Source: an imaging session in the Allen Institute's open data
# Motor cortex cells follow the tongue while noise earns the water

In this session a mouse was meant to earn water by activating one neuron in its motor cortex. It appeared to do very well. The water spout arrived on all 147 trials, even though the task was made harder three times. Yet the chosen cell was no brighter during trials than between them. Its signal was so faint that random flicker in the measurement was enough to move the spout.

The clearest biology lies in other cells of the same field. Three of them became active when the mouse licked, whether or not there was water. The strongest behaved like a switch: it rose about as far for one lick as for ten, and stayed up for as long as the licking lasted. The same three cells were already fluctuating together before the task began.

## The circuit and the experiment

Licking is organised at two levels. Brainstem circuits generate the rhythm of the tongue, and frontal cortex helps to determine when and where the animal licks. In mice, neurons of the tongue and jaw motor cortex encode lick direction and are needed for licking to the opposite side (Mayrhofer et al., 2019, Neuron). In nearby premotor cortex, firing relates more to a whole run of licks, called a bout, than to each lick within it (Giordano et al., 2023, Journal of Neuroscience).

The upper layers of motor cortex can also be trained. When one layer 2/3 neuron controls a reward spout, mice typically raise its activity within tens of trials, and brief bursts in that cell carry the spout most of the way (Daie et al., 2026, bioRxiv preprint).

Here, 31 hand-picked cells were imaged 120 micrometres deep in primary motor cortex, in upper layer 2/3, at 58 frames per second. The field is not known to lie in the tongue and jaw area. Three minutes of rest were followed by 31 minutes of task. The mouse was a female of nearly six months that carried the gene-editing enzyme Cas9. The records name no edited gene, activity indicator, cell type or stage of training. I treat brightness as a calcium signal and give changes as a percentage of each cell's baseline. Background light is included, so true cellular changes are probably larger.

Each trial began with a tone. Whenever the chosen, or conditioned, cell was brighter than a threshold, the spout advanced, at a speed proportional to the excess. It had ten seconds to cover 7 millimetres. A lick within two seconds of its arrival released water, which the mouse collected on 133 trials. The spout then stayed within reach for at least three seconds, and withdrew for the next trial only once the conditioned cell was briefly dim.

That interval provided a useful natural experiment, because the mouse kept licking the dry spout. It made 306 dry bouts between trials, counting a pause of half a second as the end of a bout. Of these, 69% had only one or two licks. Drinking bouts had a median of ten. Within bouts the tongue ran at about six licks per second. Licking could therefore be seen apart from the tone, the spout's approach and the delivery of water.

## The licking cells

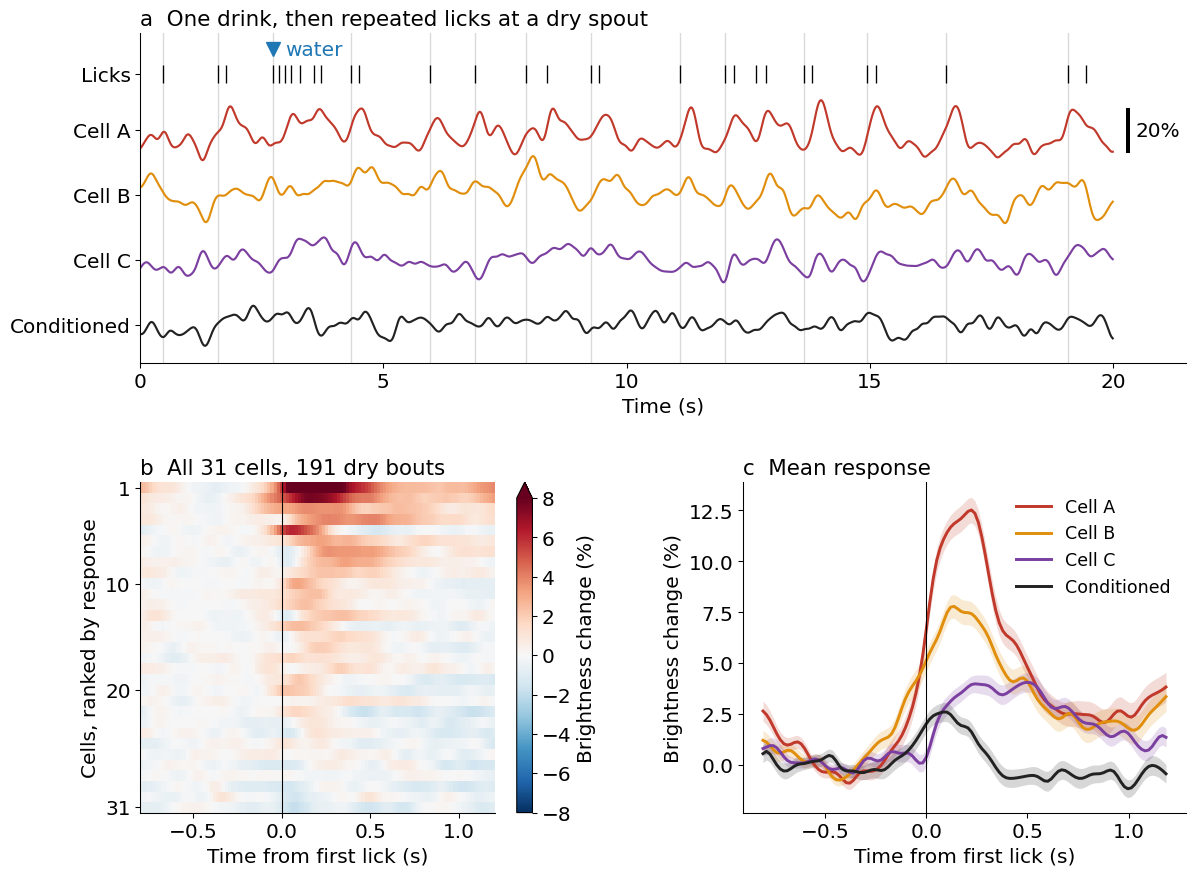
**1. Licking brightens much of the field weakly and a few cells strongly.** The figure shows an example stretch and the average of 191 dry bouts that followed a pause of at least a second. Shading gives the standard error. Twenty of the 31 cells brightened more than they did at randomly shifted times, and at most one dimmed. The median cell changed by only 1.1% over the first 0.4 seconds.

Three cells, which I call A, B and C, followed licking best. They rose by 10.4%, 6.7% and 3.2%, and cell A rose on 93% of individual bouts. In held-out parts of the session, lick times predicted 25% of the variation in A from one quarter second to the next, 7% in B and 15% in C. The figure for the median cell was 1%. Two other cells rose about as much as C but tracked licking less closely.

The three came on in order. B was halfway to its peak 60 to 80 milliseconds before the tongue touched the spout, A at the moment of contact, and C about 50 milliseconds afterwards. One weaker cell rose at least as early as B, and two followed at 130 to 150 milliseconds. Since calcium lags firing, touch on the tongue cannot be what starts B or A. They need not be commanding the movement, however. In the study by Giordano and colleagues the mouth began to open about 60 milliseconds before contact. B and A could carry a motor command, a copy of one, or early feedback from the jaw, while the later cells could follow the movement once it is under way.

Some of the weak responses are probably mechanical. The brain shifted at the start of a dry bout, by under a micrometre on average, and cells that were sensitive to focus tended to show larger early responses (rank correlation 0.51). With motion and the glow shared across the field discounted, 10 to 12 cells still brightened. A, B and C kept responses of 9.1%, 5.5% and 2.5%. The conditioned cell had a brief lick response of 1.6%, which the same correction at least halved.

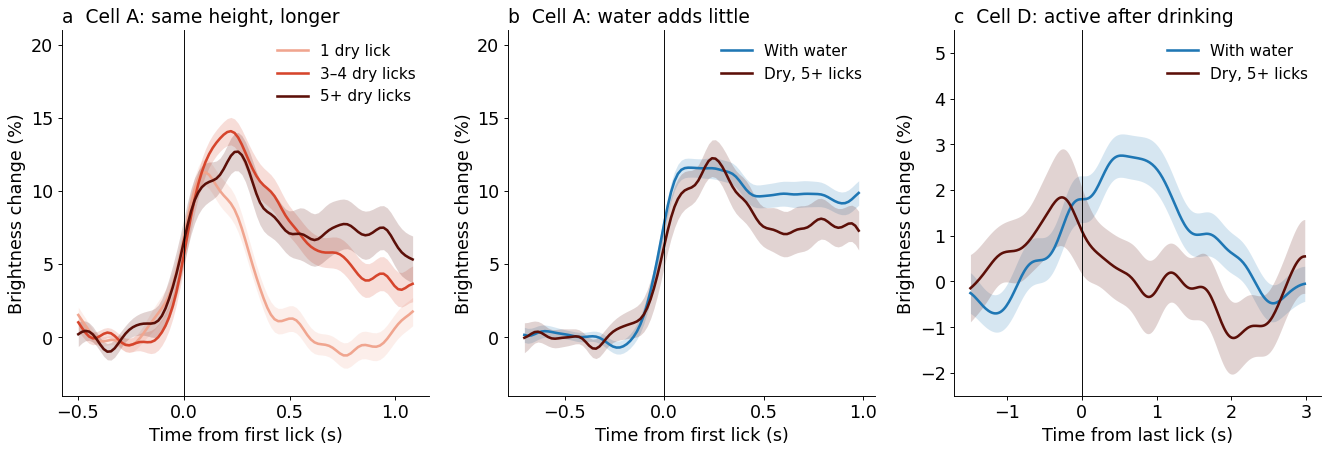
**2. Cell A marks how long a bout lasts, at a nearly fixed height.** In the first 0.3 seconds, A rose by 10.5% for a single dry lick, 11.2% for dry bouts of five or more licks, and 11.8% for drinking bouts. Across dry bouts, this initial height was unrelated to the number of licks (rank correlation 0.05).

What changed was duration (panel a). Measured at half height, the response lasted 0.36 seconds for one lick and much the same for two, 0.6 seconds for three or four, up to 1.0 second for five or more, and 1.9 seconds for drinking. During long bouts it sagged somewhat from its first peak and then held. After the last lick of a drink, it fell back to baseline within about 0.4 seconds. Cell C behaved differently, building more slowly and reaching its larger values only when licking continued.

A's response also outlasted a change in the animal's habits. From the first third of the session to the last, dry bouts fell from 39 to 15 per minute of waiting and lengthened from 2.0 to 3.6 licks on average. Early on they recurred about every 1.2 seconds, and A pulsed with them. Its response per bout stayed at 9.8%, 10.9% and 10.7% across the three thirds. Whatever made the mouse try less often, perhaps fading thirst, left the size of this cell's signal unchanged.

A plausible mechanism is that A receives an input that is on throughout a bout, while the brainstem supplies the individual strokes. That would agree with the bout-level firing known from premotor cortex. It is not the only possibility. A fast indicator reporting a small burst on every lick could also level off quickly, and these signals cannot resolve spikes.

**3. Water adds little during licking, but one cell may stay active after a drink.** The 133 drinking bouts can be compared with 40 long dry bouts (panel b). Between 0.2 and 0.8 seconds into the bout, A rose by 10.2% with water and 8.9% without. B rose by 4.3% and 5.0%, and C by 4.4% and 4.5%. None of these differences was reliable, although an extra three or four percentage points in A cannot be excluded. Once licks and trial events were known, water delivery explained at most a further 0.5% of the variation in any cell. An average taken only around rewards would have made these three look like reward cells. They mostly report the act of collecting it.

A fourth cell, D, was a possible exception (panel c). From 0.3 to 1.5 seconds after the last lick of a drink, it stood 2.3% above baseline, at a time when A and C had largely fallen back. After long dry bouts it was at baseline. The effect appeared in each third of the session, at 1.9%, 2.3% and 2.6%, and kept its size after correction for motion. It is still tentative: in one cell found among 31 the difference could be chance, and the dry bouts were shorter than the drinks. My guess is that D follows swallowing or the mouth movements that clear the water.

**4. The departing spout activates licking cells without any recorded lick.** The spout withdrew about 0.75 seconds before each tone. On 57 withdrawals with no tongue contact nearby in time, three cells brightened promptly. A rose by 6.0%, B by 3.5%, and one of the late-responding lick cells by 3.4%. The responses of A and B clearly survived correction for motion and shared glow, at somewhat reduced size. C followed more slowly and stood 3.5% higher in the half second after the tone.

The tone itself produced no reliable further rise in any cell, though its effect is hard to separate from that of the withdrawal just before it. One simple explanation for these responses is that the mouse reached for the retreating spout and missed, since the sensor records only contact. If so, even the later cells do not need the tongue to touch anything. Alternatively, the cells may also respond to the sound or feel of the moving spout. Either way, they are not exclusive reporters of completed licks.

## Shared activity and rare bursts

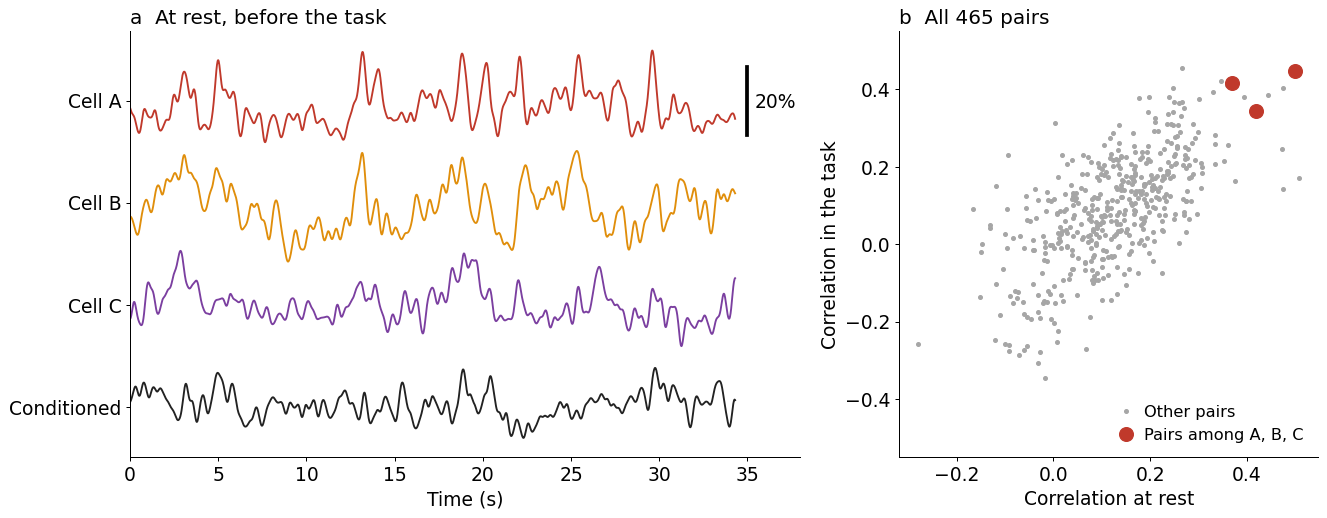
**5. The licking cells were coupled before the task began.** At rest, the three pairs among A, B and C had correlations of 0.37 to 0.50, measured over half-second intervals with slow drift removed. The median pair in the field had 0.13. Although these cells were singled out by their licking responses, at rest they formed the second most correlated of all 4,495 possible trios. During the task their correlations were much the same, at 0.34 to 0.45.

Motion and shared glow account for only part of this. With both discounted, the resting correlations were 0.26 to 0.39. Nor are the three signals likely to be one cell counted repeatedly, because their frame-to-frame noise was independent and their lick responses differed in timing and shape. They remained correlated, at 0.22 to 0.35, in stretches of the task with no recorded licks. The conditioned cell stood outside the group, with correlations of 0.10 to 0.16 at rest and about zero in the task.

So this session's rewards did not create the group. Common input related to the mouth is the most economical explanation, since unrecorded mouth movements probably continued at rest. Connections among the three could contribute, but correlation cannot show that. The group's distinctness may also be overstated, because noise hides the coupling between cells with fainter signals.

**6. Large events are rare, and the largest come mostly from two cells.** Across all 31 cells and 31 minutes, only about 80 peaks exceeded 25% above baseline, or 50 to 100 depending on how the baseline is drawn. There were three dips of that size, so few of the peaks are likely to be noise. Twelve cells produced them. A and B supplied 24, as the crests of swells lasting about a second. Most peaks occurred in one cell at a time, although five pairs fell within half a second of each other, where chance would give one or two.

Just 22 events exceeded 30%, and at their peaks the rest of the field was typically up by only 1%. Fourteen came from two cells other than A, B and C. These were sharp, lasting about 0.4 seconds, and the largest reached 75%. They are probably bursts of spikes in individual neurons, in keeping with the sparse firing generally seen in layer 2/3. Bursting did not exclude a link to movement, since one of the two cells also had a weak, late lick response. The conditioned cell produced no large event at all.

## The conditioned cell

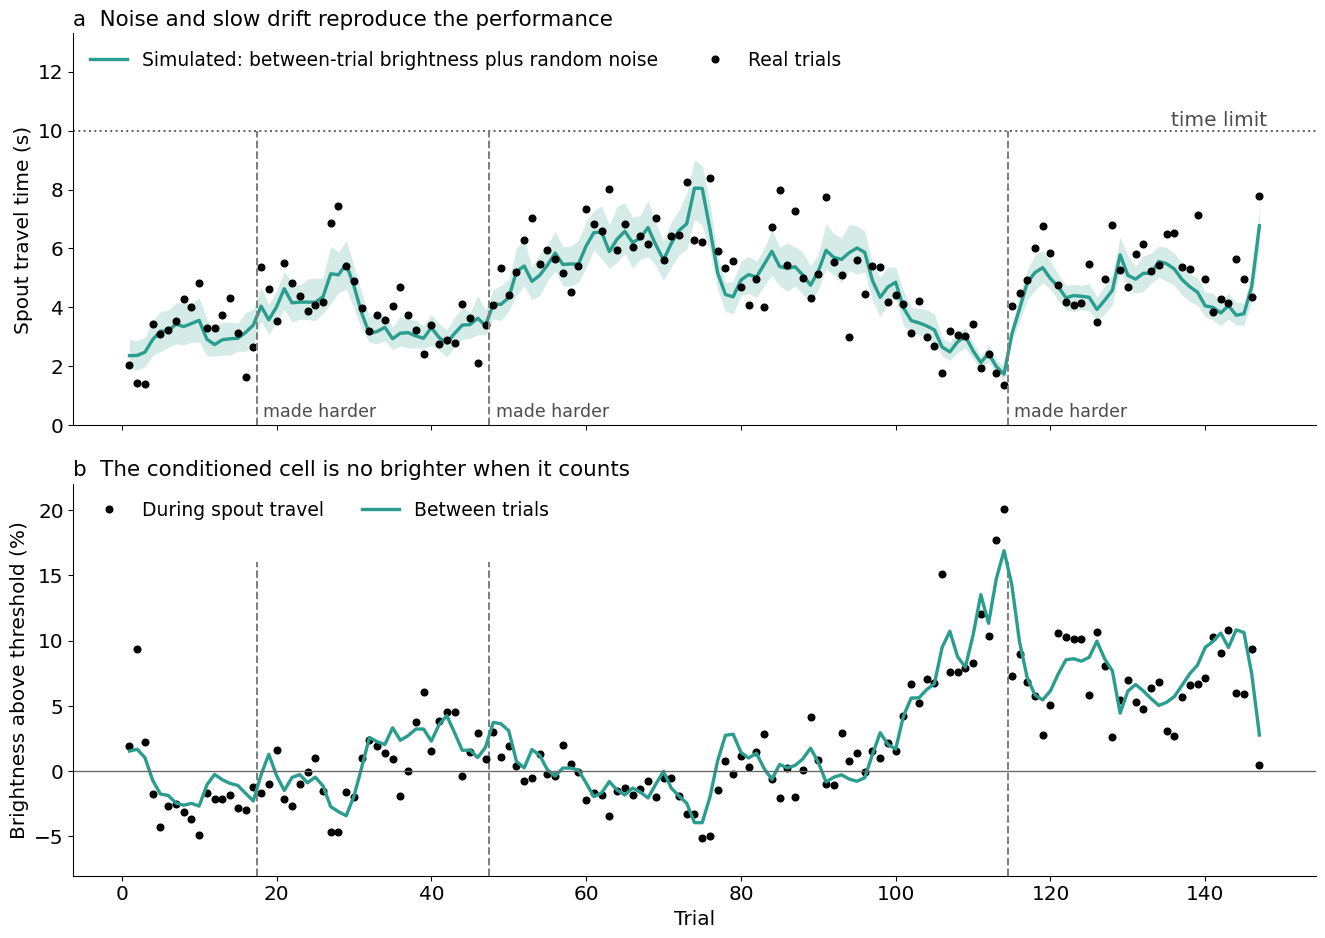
**7. The spout needed no task-related activity from the conditioned cell.** The spout's control signal did follow this cell and no other. But the cell's measured brightness jumped by about 14% from frame to frame, and about 95% of that variance was featureless noise, as expected when few photons are collected. With the flicker smoothed away, its largest rise was 17% and its largest dip 16%. It lacked the one-sided peaks of a bursting neuron, though weak firing could be hidden in the noise.

The threshold sat almost exactly at the cell's median resting brightness, as is standard for this task. Upward flickers advanced the spout, and downward flickers did not pull it back. With so faint a cell, the apparatus worked as a ratchet that turned noise into steady progress.

A simulated cell, given only the real cell's brightness between neighbouring trials plus random noise, succeeded in more than 99% of 14,700 attempts. Its median travel time was 4.4 seconds, against 4.7 seconds for the real trials. It also followed their changes over the session, with a correlation of 0.82, although the real trials scattered more widely (panel a, where the band holds 90% of simulations). In contrast, the real signal with its fast flicker smoothed away would have met the deadline on only 55 of the 147 trials. Most of those came late, when slow brightening had lifted the cell above threshold.

The real cell was 0.4% dimmer during spout travel than between trials, and this difference showed no trend across the session (panel b). The slight dimming should not be read as inhibition, because most cells shared it and the image was less stable while the spout moved. The 14 unrewarded trials were all failures to lick in time after the spout had arrived.

**8. What looks like learning follows a slow brightening of the field.** The experimenter made the task harder in three steps, leaving the threshold fixed but finally requiring about three times as much signal above it for the same speed. Each step lengthened the median travel time over the next ten trials, by 1.0, 2.4 and 2.1 seconds. Between the second and third steps, travel time then fell from 6.4 seconds at its slowest stretch to 2.6 seconds. Taken alone, that is a convincing learning curve.

Over the same stretch, however, the conditioned cell brightened by 13% between trials, when brightness earned nothing and delayed the next trial. Despite the faster spout, trials came no more often. The median cell brightened by 7%, a rise that alone would have cut the simulated travel time to 3.6 seconds, and three cells brightened more than the conditioned one. From the first five minutes of the task to the last five, 28 of the 31 cells brightened, by a median of 16%. The conditioned cell gained only 8%.

A sustained rise in firing would be a legitimate way to move the spout, and the conditioned cell's above-average rise in mid-session leaves room for one. Against that reading, its brightness fell partway back just after the last increase in difficulty, when it would have been most useful. The field also drifted sideways during the session, and many cells changed brightness abruptly together about halfway through. Changes in focus or optics, or a slow change in the state of the tissue, are likelier causes than learning specific to this cell.

## What the session shows

In this one mouse, a small group of superficial motor cortex cells became active around the start of lick bouts, largely regardless of reward. Its strongest member rose to much the same height each time and signalled the duration of licking, and the group's coupling predated the day's task. These cells were hand-picked and their signals faint, so the proportions should not be extended to motor cortex as a whole.

The conditioned cell showed none of the growth in trial-related bursting reported in other mice. That says little about this animal's capacity to learn, and nothing about Cas9. Reinforcement can favour a pattern of activity only if the pattern changes the outcome. Bursts would still have brought the water a few seconds sooner, but the spout arrived every time without them, so the pressure to learn was probably weak. My guess is that, from the mouse's side, the task was simply to wait for the spout and then lick. Licking is what the clearest cells reported.

